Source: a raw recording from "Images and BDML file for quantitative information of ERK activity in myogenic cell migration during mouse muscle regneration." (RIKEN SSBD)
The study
Hindlimb muscle of live mice was injured with cardiotoxin and imaged by two-photon microscopy. At 3 days after injury, mice were imaged before and after DMSO, a MEK inhibitor or a CDK inhibitor.

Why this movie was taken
It is one recording of that collection, from an R26R-EKAREV/Pax7-CreERT2 mouse 3 days after injury, after intravenous roscovitine (CDK1/2 inhibitor, 0.05 mg/kg, per the file name). Time since injection is unknown; the injection is not in the movie. Green: EKAREV-NLS nuclei of Pax7-lineage myogenic cells (CFP and FRET summed, so brightness does not report ERK activity). Magenta: tdKeima in non-recombined cells, mainly myofibres. Channel identities are inferred; autofluorescence and bleed-through are possible. Single panel, 5 frames at 0, 5, 10, 15 and 20 min, 0.795 µm per pixel (field about 500 µm wide). Each frame projects an 80 µm stack (green maximum, magenta mean), so depth is lost. Sideways drift was removed; depth drift and deformation remain, so nuclei may fade, appear or shift together. A new file starts at frame 4, where focus and brightness can step.

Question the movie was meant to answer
How do the positions and shapes of myogenic nuclei behave over time in regenerating muscle after CDK1/2 inhibitor injection?

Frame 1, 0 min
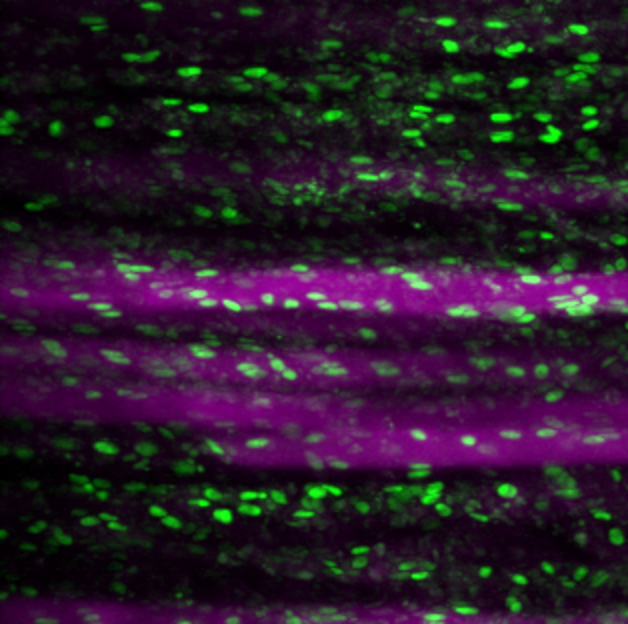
This hindlimb muscle is rebuilding itself three days after cardiotoxin, a toxin that kills myofibres but spares many of their stem cells and leaves laminin ghosts of the fibres behind (PMC4726569). Pax7-positive satellite cells normally lie quiescent beneath the basal lamina. After injury they activate, divide and migrate as myoblasts, and later fuse into new fibres. In other studies, these "ghost fibres" guide this migration and orient division along the fibre axis.

EKAREV-NLS marks the nuclei of the Pax7 lineage, and they are already abundant, consistent with an expanded progenitor pool. Most are elongated, roughly 8 to 17 µm long, and lie within about 30° of the fibre axis, as expected of cells confined in longitudinal tracks. Many fill the lanes lacking tdKeima, probably where fibres degenerated. Others form rows along tdKeima-rich fibres that probably survived, although the projection cannot show whether they lie on, in or above them. Paired or clustered nuclei are not safe evidence of recent division: partners lie more often in one oblique direction than its mirror image, so tissue movement during the stack probably recorded some nuclei twice.

Roscovitine has already been given. By inhibiting CDK1/2 it should hinder S-phase progression and mitotic entry, and it slowed movement in cultured endothelial cells (PMC3787057). I see no unambiguous mitotic figure, but a soluble nuclear reporter should spread through the cell when the nuclear envelope breaks down, so mitoses are easy to miss.

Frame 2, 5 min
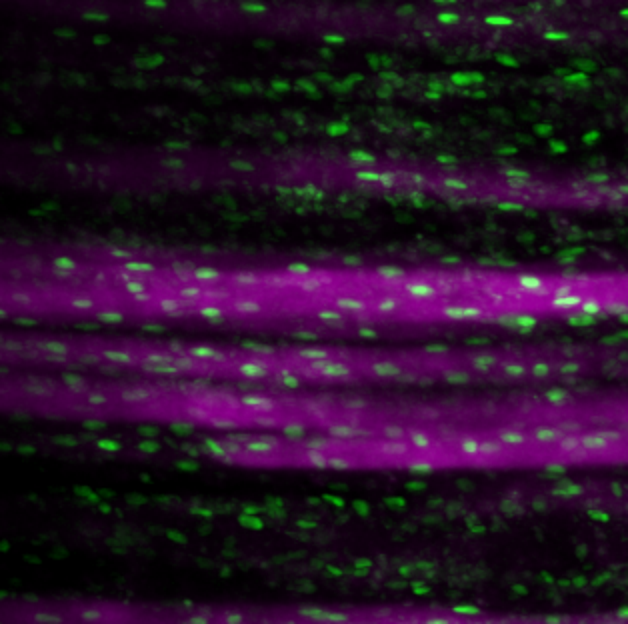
The regenerating tissue deforms in these 5 minutes and carries its myogenic cells with it. In the fibre-poor lanes on both sides of the surviving fibres, many of the Pax7-lineage nuclei that can be matched now lie about 7 to 11 µm to one side, all in the same direction across the fibre axis. Nuclei along the lower tdKeima-rich fibres mostly move only a few micrometres, and some in the upper lane hold still beside shifted ones, so layers at different depths have probably slid past one another. Crawling cannot explain this: it would need over 80 µm/h in unison, across the tracks the cells are expected to follow.

The same movement changes which cells are sampled. Bright nuclei become scarce in the lanes, far less so along the lower fibres. On the brightest fibre, several neighbouring nuclei of one row disappear, while others in that row, including a touching pair, stay. The missing stretch probably left the imaged depth or blurred, because death or migration would not remove so many cells together this fast.

Nuclei that can be matched keep their elongated, fibre-parallel shape. I see no convincing mitotic figure or separating daughters, but with so many nuclei lost from view that says little about CDK1/2 inhibition.

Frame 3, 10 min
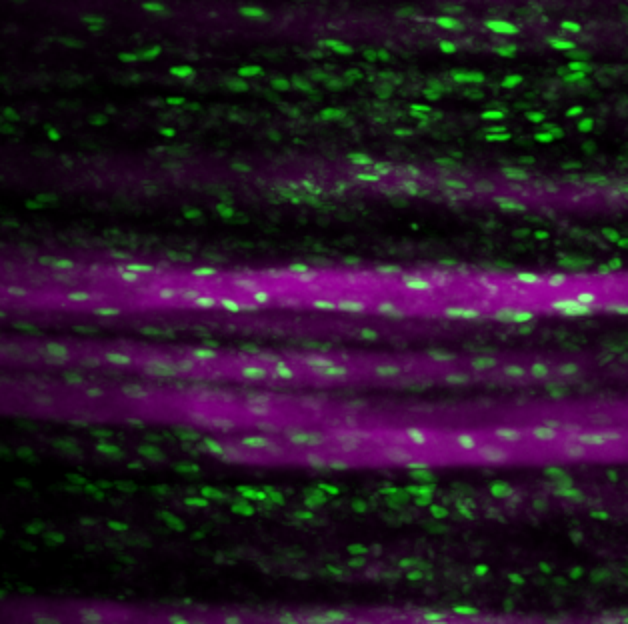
The tissue springs back during these five minutes. In the fibre-poor lanes on both sides of the surviving fibres, many Pax7-lineage nuclei shift together by about 7 to 13 µm across the fibre axis, reversing the displacement of the previous interval and returning close to where they lay at 0 min. Nuclei along the lower tdKeima-rich fibres and a touching pair at the edge of the brightest one scarcely move, while several elsewhere on that fibre shift by an intermediate amount.

Such coordinated displacement would equal roughly 100 to 150 µm/h, well above the tens of µm/h expected of myoblasts, and it runs across rather than along their tracks. A recoil of the tissue, perhaps after a slight muscle twitch or a change in tension, explains both the shift and the return of several nuclei that had vanished from the row on the brightest fibre. The lanes also regain part of their bright nuclei, so much of the earlier loss was sampling rather than cell death.

Matched nuclei keep their elongated shape and tilt. Relative to 0 min, one bright nucleus in the upper lane lies about 12 µm further along the lane, against about 5 µm for its neighbours, a first hint of individual migration. Side-by-side nuclei in that lane need not be daughters, since no preceding division is visible.

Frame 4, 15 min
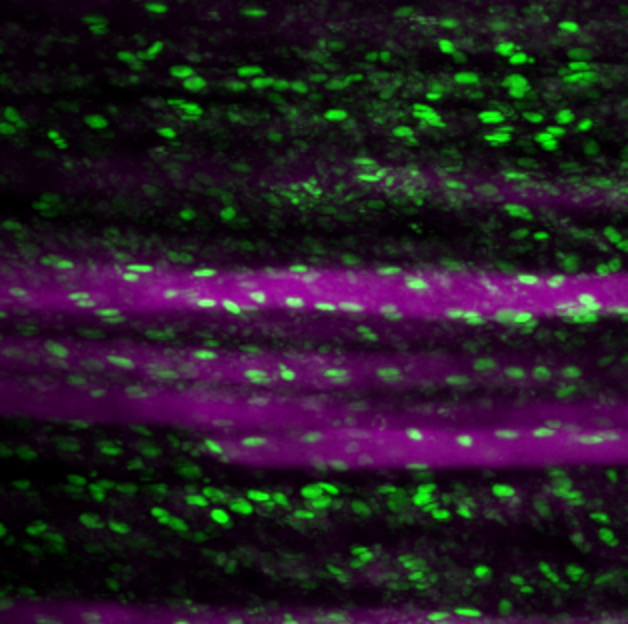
Most myogenic cells stay in place once the tissue has recoiled. Matched Pax7-lineage nuclei, both in the lanes and along the tdKeima-rich fibres, move only about 1 to 3 µm and keep their length and tilt. Even typical myoblasts would cover only a few micrometres in this time, so roscovitine cannot be credited with the stillness. A few cells do seem to be crawling: the bright nucleus in the upper lane advances about 9 µm further along the fibre direction while its neighbour barely moves, and two others, in the lane above the brightest fibre and on that fibre, advance about 2 to 4 µm the same way.

Many nuclei now look paired or stepped, which could pass for a burst of division. Several partners, however, lie about 7 to 14 µm away in the same oblique direction, in widely separated lanes and fibres, and even a tiny bright speck is doubled. The copies fall on the side toward which the tissue moved at 5 min, so a similar brief movement while the stack was collected probably recorded the same objects twice. The nuclei that fade near one edge of the field, and a bright one reappearing on the main fibre where one lay at 0 min, more likely reflect changed depth. I see no clear mitosis.

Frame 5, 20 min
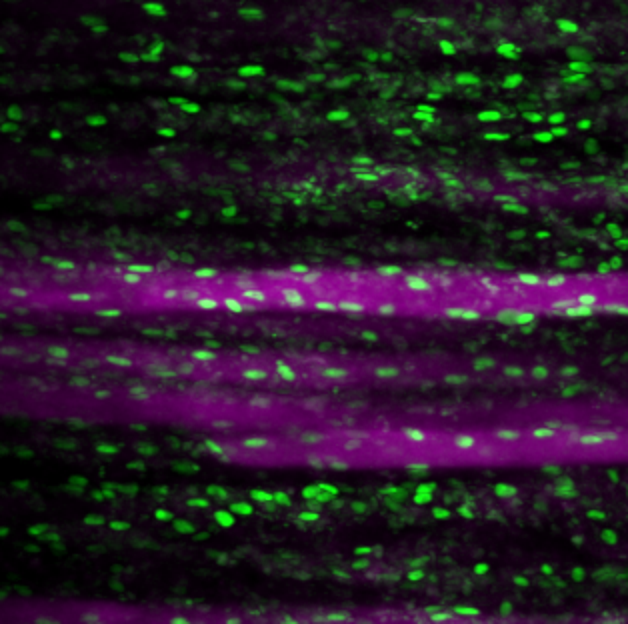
Most myogenic cells remain almost stationary, and the apparent burst of paired nuclei resolves without needing division or fusion. In widely separated lanes and along the main tdKeima-rich fibre, many Pax7-lineage doublets become single nuclei, while the retained partner stays within a few micrometres of its earlier place and keeps its length and tilt. Cells could not all lose a neighbour this way in five minutes, so tissue movement during the previous stack had probably recorded them twice.

A small minority keep moving lengthwise. The nucleus tracked in the upper lane advances another 6 to 7 µm in the same direction while its neighbour stays put, and two others, in the lane above the brightest fibre and on that fibre, continue the same way by about 2 to 4 µm. Steady progress in one direction beside still neighbours is what a myoblast crawling along its track would show, and tissue drift would not single out these cells.

Some side-by-side nuclei persist in the upper lane and are probably real neighbours, though not demonstrably sisters. A few nuclei on the fibres look broader or more oblique, perhaps from altered depth rather than turning. I see no clear mitosis. Twenty minutes without a matched control cannot separate CDK1/2 inhibition from naturally infrequent division and slow migration.

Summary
In this hindlimb muscle, three days after cardiotoxin, Pax7-lineage progenitors crowd the lanes lacking tdKeima and line tdKeima-rich fibres that probably survived. In other studies, basal laminae left by dead fibres guide such cells, and the mostly elongated, fibre-parallel nuclei here fit that.

At 5 min the nuclei of the fibre-poor lanes were carried together about 7 to 11 µm across the fibre axis and many faded, while those on the lower fibres hardly moved. By 10 min the lanes had sprung back and many lost nuclei, including part of a row on the brightest fibre, had returned. This was tissue deformation, not cell behaviour. Oblique doublets, prominent at 15 min and also present at 0 min, had mostly resolved by 20 min, which indicates tissue motion during the stack rather than division.

Most matched nuclei ended about 2 to 4 µm from their 0 min positions, and nine in ten within about 9 µm, with length and tilt kept. A few travelled steadily along the fibres. I saw no clear mitosis.

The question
The movie answers partly. After roscovitine, most myogenic nuclei keep their position, elongated shape and fibre-parallel orientation over 20 minutes, while a small minority probably move lengthwise. The 10 and 20 min frames are the cleanest for judging motion and shape. The 5 min frame samples displaced tissue, and the 0 and 15 min frames contain doubled nuclei. Broader nuclei at 20 min may reflect depth.

The movie does not show what CDK1/2 inhibition does. It has no pre-injection or vehicle comparison and the time since injection is unknown. Stillness alone is not a drug effect: in another mouse imaged before any injection, matched nuclei also moved only about 1 to 2 µm per 5 minutes relative to their neighbours. Absence of mitosis means little over 20 minutes, the more so because a soluble nuclear reporter should disperse when a cell divides.

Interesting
1. Three nuclei advance the same way along the fibres while neighbours stay: in the upper lane (about 27 µm in 20 min, about 19 µm after subtracting its neighbours' shift), in the lane above the brightest fibre (about 16 µm), and on that fibre (about 12 µm, ending more elongated and oblique). These may be myoblasts still migrating under roscovitine, at roughly 35 to 60 µm/h. Confidence is moderate, because all are lost at 5 min. Test: three-dimensional tracking every minute, with vehicle controls.

2. In the upper lane, a bent nuclear profile at 0 min is replaced by separate nuclei about 13 to 14 µm apart from 10 min onward. They are probably overlapping neighbours, perhaps with a doubled image at 0 min; recent daughters are possible but no mitosis was seen. Confidence is low. Test: multicolour clonal labelling with a chromatin marker.

3. Irregular patches of specks smaller than nuclei persist beside a faint tdKeima-containing fibre. Similar speck clusters appear in an uninjured muscle of the same collection, which favours autofluorescent material, perhaps in resident cells, over injury debris. Dying cells or debris inside macrophages remain possible. Confidence is high that they persist, low on identity. Test: spectral imaging, then F4/80 and TUNEL staining.

